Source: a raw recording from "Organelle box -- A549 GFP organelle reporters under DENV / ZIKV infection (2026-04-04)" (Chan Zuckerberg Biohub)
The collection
Live human lung adenocarcinoma A549 cells, each well carrying one GFP-tagged organelle marker, were imaged every 6 h uninfected or after adding Dengue or Zika virus. For this marker there are 18 fields per condition, from two wells each; fields of one well may overlap and are not independent replicates.

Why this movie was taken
It is one field of Zika well B3, recorded as part of this set and not chosen for what it shows. Left: GFP-tagged GOLGA2, a Golgi apparatus marker. Right: label-free phase, one plane, reconstructed from brightfield. No channel reports which cells are infected. There are 5 frames, at 0, 6, 12, 18 and 24 h after the first; filming began a few hours after virus was added, dose not given. Scale 0.352 µm per pixel. GFP is a spinning-disk confocal maximum projection that may not span the cells' whole depth, reduced in size, at fixed contrast with gamma 0.7; the brightest parts can saturate. Bleaching, drift and focus are uncorrected. Cells can move, divide or detach unseen between frames.

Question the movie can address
Do the GOLGA2 signal and the cells' appearance in phase change over 24 h in a Zika-exposed well, and if so how, compared with uninfected and Dengue wells?

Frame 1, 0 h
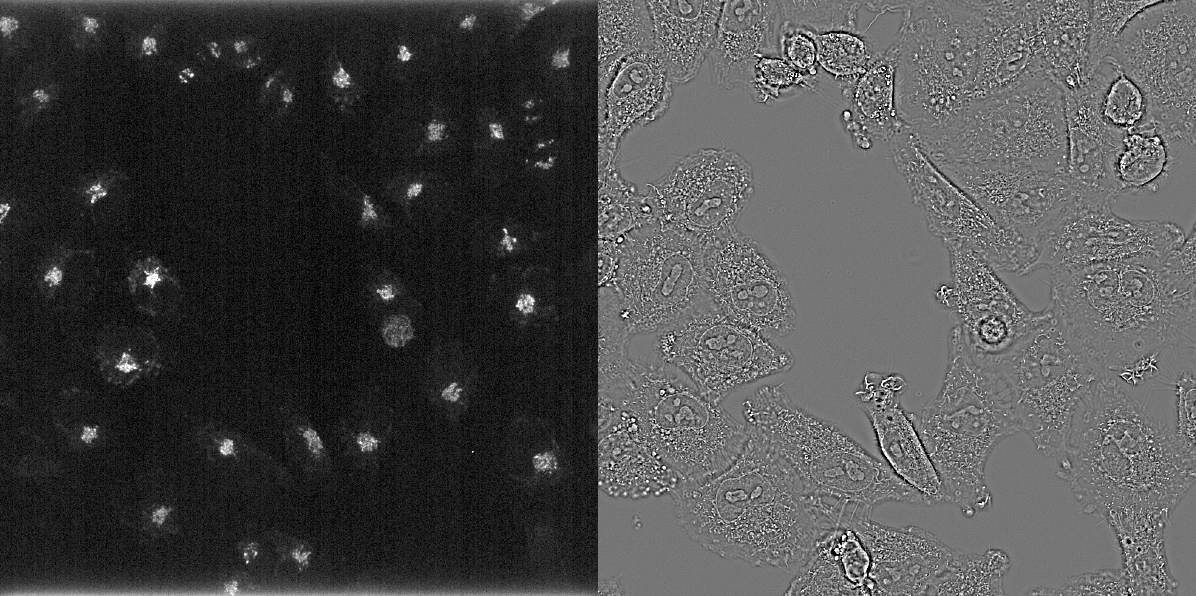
These A549 cells are early in a Zika exposure, and most still have an interphase Golgi. GOLGA2 (GM130) is a cis-Golgi matrix protein that helps tether vesicles arriving from the ER and link stacks into a ribbon, which microtubules and dynein normally hold near the centrosome. Other work shows that Zika replicates on ER membranes and that its particles leave through the Golgi, where glycans are processed and furin cleaves prM. The film therefore asks whether this compartment changes as infection could be progressing.

In most spread cells, GOLGA2 forms one compact cluster about 5–8 µm across, consistent with a gathered ribbon. Two neighbouring flat cells also carry fainter puncta around a bright cluster, perhaps from higher expression or more peripheral Golgi elements. The cells have smooth-edged nuclei with clear nucleoli and granular cytoplasm, and they border open, cell-free substrate.

Several small rounded cells instead hold GOLGA2 in separate pieces. Some lie in pairs and may be reassembling their Golgi after division, but stress or poor attachment could also explain them. One round body, about 10 µm wide, has GOLGA2 spread throughout; it could be mitotic, though it is small for that, or dying. With no infection marker, none of this can be assigned to virus.

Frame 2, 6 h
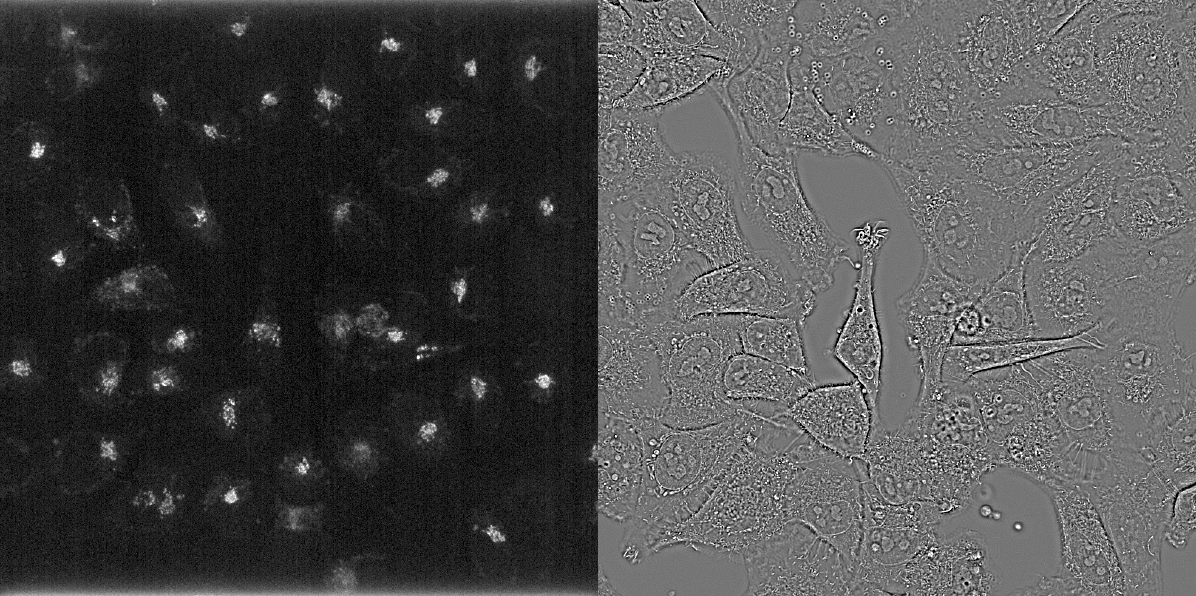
Over these six hours the A549 cells have mostly spread and migrated into open substrate. Flat cells with clear nucleoli now fill much of the former gap, and the rounded groups seen at 0 h are gone from their places. That fits reattachment or post-division spreading better than widespread death, though six-hour gaps prevent tracking each cell and some may have detached.

Most cells keep GOLGA2 in a compact cluster, so the ribbon is largely maintained. A minority now show looser puncta, or a faint cluster within cell-wide haze. Ribbon unlinking before division, Golgi reorientation during migration, early infection or different focus could each explain this, and nothing here identifies infected cells.

The round GOLGA2-filled body appears to persist beside a compact Golgi, still about 10 µm wide. Mitosis normally lasts about an hour, so I now favour a dying cell or an engulfed remnant over the mitotic reading.

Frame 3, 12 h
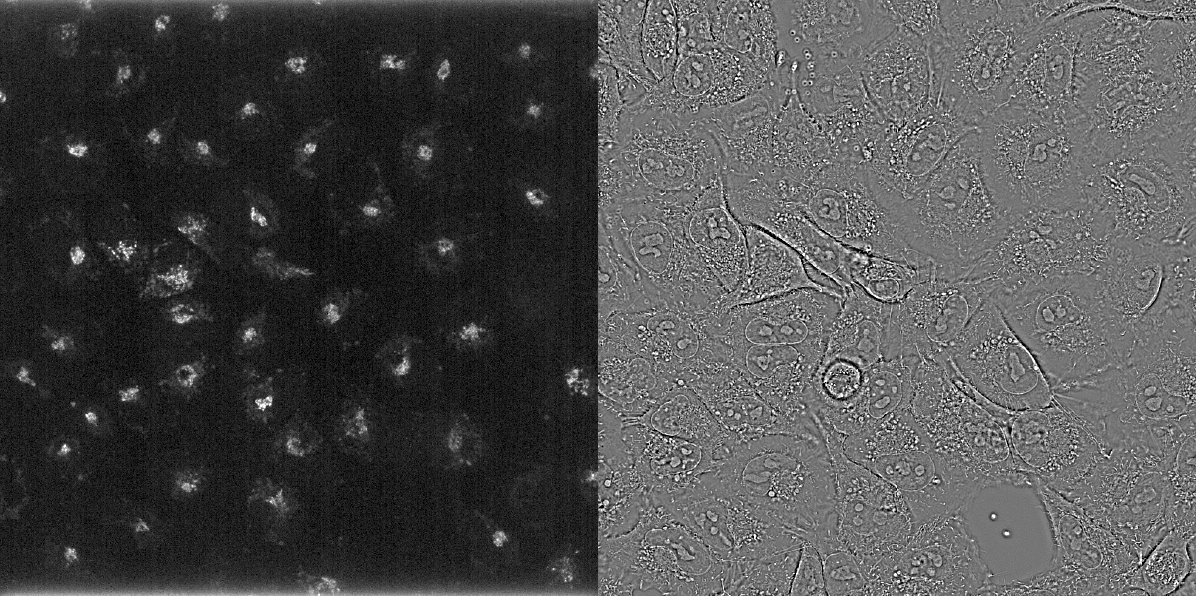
The A549 sheet has nearly closed. Cells spread and crept into the central gap present at 6 h, leaving one small opening near the edge of the field. Nuclei and nucleoli remain distinct and there is no widespread rounding or loss, so any infection has not yet produced obvious cytopathic change.

Most cells still hold GOLGA2 beside the nucleus, but several clusters are looser, sometimes curved or ring-like around a dim centre, with faint surrounding signal. The widest spreads lie in and beside the narrow, thick-edged cells closing the gap, one with GOLGA2 drawn out along its length. Cell shape and migration probably explain these best. Early ribbon loosening by virus is possible, but similar loose clusters existed at 6 h.

The round GOLGA2-filled body is no longer at its earlier site, consistent with clearance, detachment or movement. A round body about 12 µm wide elsewhere carries little GOLGA2; it could be a dying cell, or less likely a small mitotic one.

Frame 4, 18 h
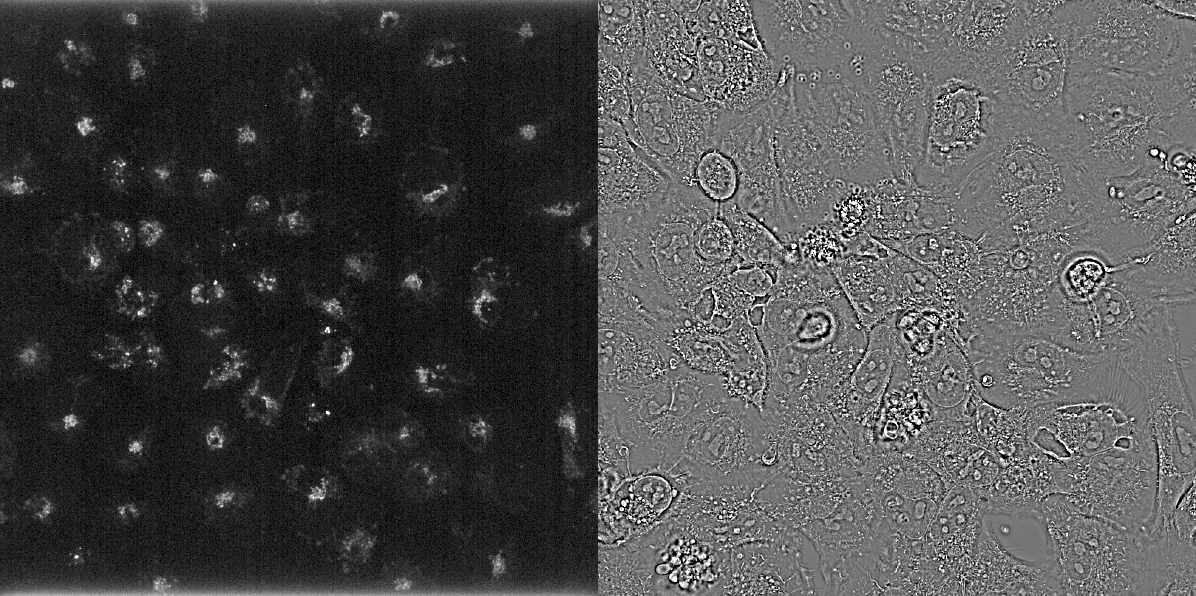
The A549 layer now shows clear damage, and the Golgi is breaking up in more cells. In the centre, several cells carry GOLGA2 as separate, sometimes swollen-looking blobs scattered around or across the nuclear area, where compact or loosely gathered clusters predominated at 12 h. Several of these cells are still attached, some with visible nuclei, so breakup is not confined to cells that already look dead. Others keep a compact cluster, as expected if infection were asynchronous.

About eight shrunken, granular or blebbed bodies have appeared, consistent with dying cells. Some hold only a few bright GOLGA2 specks, probably Golgi remnants. Nearby cells border clear, thick-edged spaces that could be vacuoles or retraction gaps; in other work, Zika can drive ER-derived vacuolation and death (PMC6971992). One smooth, rounded cell with scattered GOLGA2 could instead be dividing.

Migration, my preferred explanation at 12 h, does not readily explain this combination. Two uninfected fields filmed the same way have at most one or two such bodies each at 18 h and mostly gathered Golgi, and one is nearly as crowded, so imaging or crowding alone is unlikely. Virus-induced ribbon loss is plausible, since Zika disperses GM130 in other cell lines by 48 h (PMC8648732), as is caspase cleavage of Golgi tethers early in death.

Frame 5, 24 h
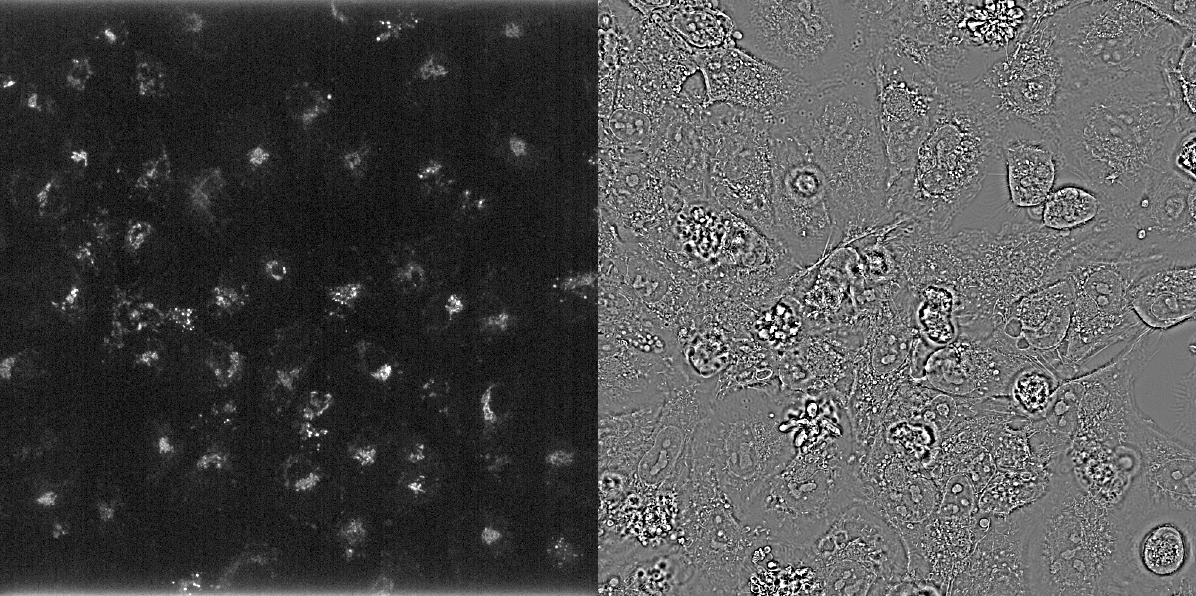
Death is spreading through the A549 layer, with about 15 shrunken, granular or blebbed bodies now, against about eight at 18 h. Several coincide with GOLGA2 split into small bright specks, which fits dispersal during death, for example by caspase cleavage of golgins and other tethers. Yet several attached, flatter cells, some beside the dying ones, also carry GOLGA2 as scattered pieces or broken arcs. Breakup may therefore begin before a cell shrinks, through early death signalling or direct viral disruption; the film cannot separate these.

Many flat cells with clear nucleoli still hold compact or loose GOLGA2 clusters, so Golgi breakup is not uniform. Two adjacent, smooth-edged rounded cells with GOLGA2 in pieces are probably new daughters rebuilding their Golgi, and a single smooth, round cell with fine GOLGA2 specks may be mitotic, so division probably continues beside death.

Over 24 h, the layer closed its gaps, then its cells began dying between 12 and 18 h. Two uninfected fields reach near-confluence with only one or two such bodies each and mostly gathered Golgi, so infection is the likelier cause. Dying cells also appear in a second Zika well and in Dengue wells, so the damage is not specific to Zika, and no marker shows which cells are infected.

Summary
GOLGA2 helps tether vesicles and link cis-Golgi stacks into a ribbon, usually held near the centrosome. Zika particles pass through this compartment after assembly at the ER, so its layout could report infection or general cell stress. At 0 h, most spread A549 cells had compact Golgi clusters and bordered open substrate. By 6 h, the cells had spread and migrated into much of that space, and by 12 h the layer had nearly closed. Most Golgi stayed gathered, although some loosened, especially among narrow cells closing the central gap. By 18 h, about eight shrunken, granular or blebbed bodies had appeared, and more cells, several still attached, held scattered GOLGA2 pieces. At 24 h there were about 15 such bodies, several with small bright specks that probably reflect Golgi breakup during death. Many flat cells still kept gathered Golgi, and an adjacent rounded pair suggested continuing division. Infection is the likelier cause of this uneven decline, because uninfected fields stayed largely healthy, but the film cannot identify infected cells.

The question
Yes, with limits. From 0 to 12 h, cells fill open substrate while most Golgi stay clustered. At 18 and 24 h, dying cells accumulate and GOLGA2 becomes more scattered, its typical spread rising from about 2.4 to 3.1 µm. Two uninfected fields, one from each well, also close their gaps, but end with one or two dying bodies each and mostly gathered Golgi (2.3–2.7 µm). Strongly granular or blebbed material covers about 12% of this field at 24 h, against under 1% in those fields, about 6% in a second Zika well and 3–5% in two Dengue wells. The phase change therefore separates virus-exposed from uninfected fields clearly. The Golgi change is smaller: an uninfected field reached 2.9 µm at 12 h, and a Dengue field matched that at 24 h. Neither change is specific to Zika. GOLGA2 signal per cluster falls by about a third, but it falls as much in one uninfected field, so dimming is not evidence of infection. One field per well was compared, and a viral effect on the Golgi separate from death is unproven. In another study, wild-type A549 cells given a low Zika dose kept their confluence for six days (PMC7349056), so early death here may depend on strain or dose.

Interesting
1. A round, GOLGA2-filled body lay against or within a cell with its own compact Golgi at 0 and 6 h. It could be an engulfed dying cell; confidence is moderate to low. Z-stacks with membrane, lysosome and caspase labels, taken every few minutes, would test this.

2. Some Golgi formed rings or crescents around dim centres from 12 h onward, including several at 24 h. In an astrocytoma line, Zika builds a ring-shaped viral compartment beside the nucleus by 24 h, with Golgi at its core and around it (PMC8699624), so these could mark infected cells. They might also wrap the centrosome or a vacuole, and occasional Golgi arcs occur in uninfected fields too. Staining for NS3 or double-stranded RNA, centrosomes and ER, with uninfected controls, would separate these.

3. The central area with the loosest Golgi at 12 h had fragmented Golgi and nearby dying cells at 18–24 h. Loosening might precede death, or local crowding might drive both; confidence is low, because an uninfected field had similar loosening at 12 h without later death. Tracking single cells with infection and caspase reporters, with and without a caspase inhibitor, would test the order.

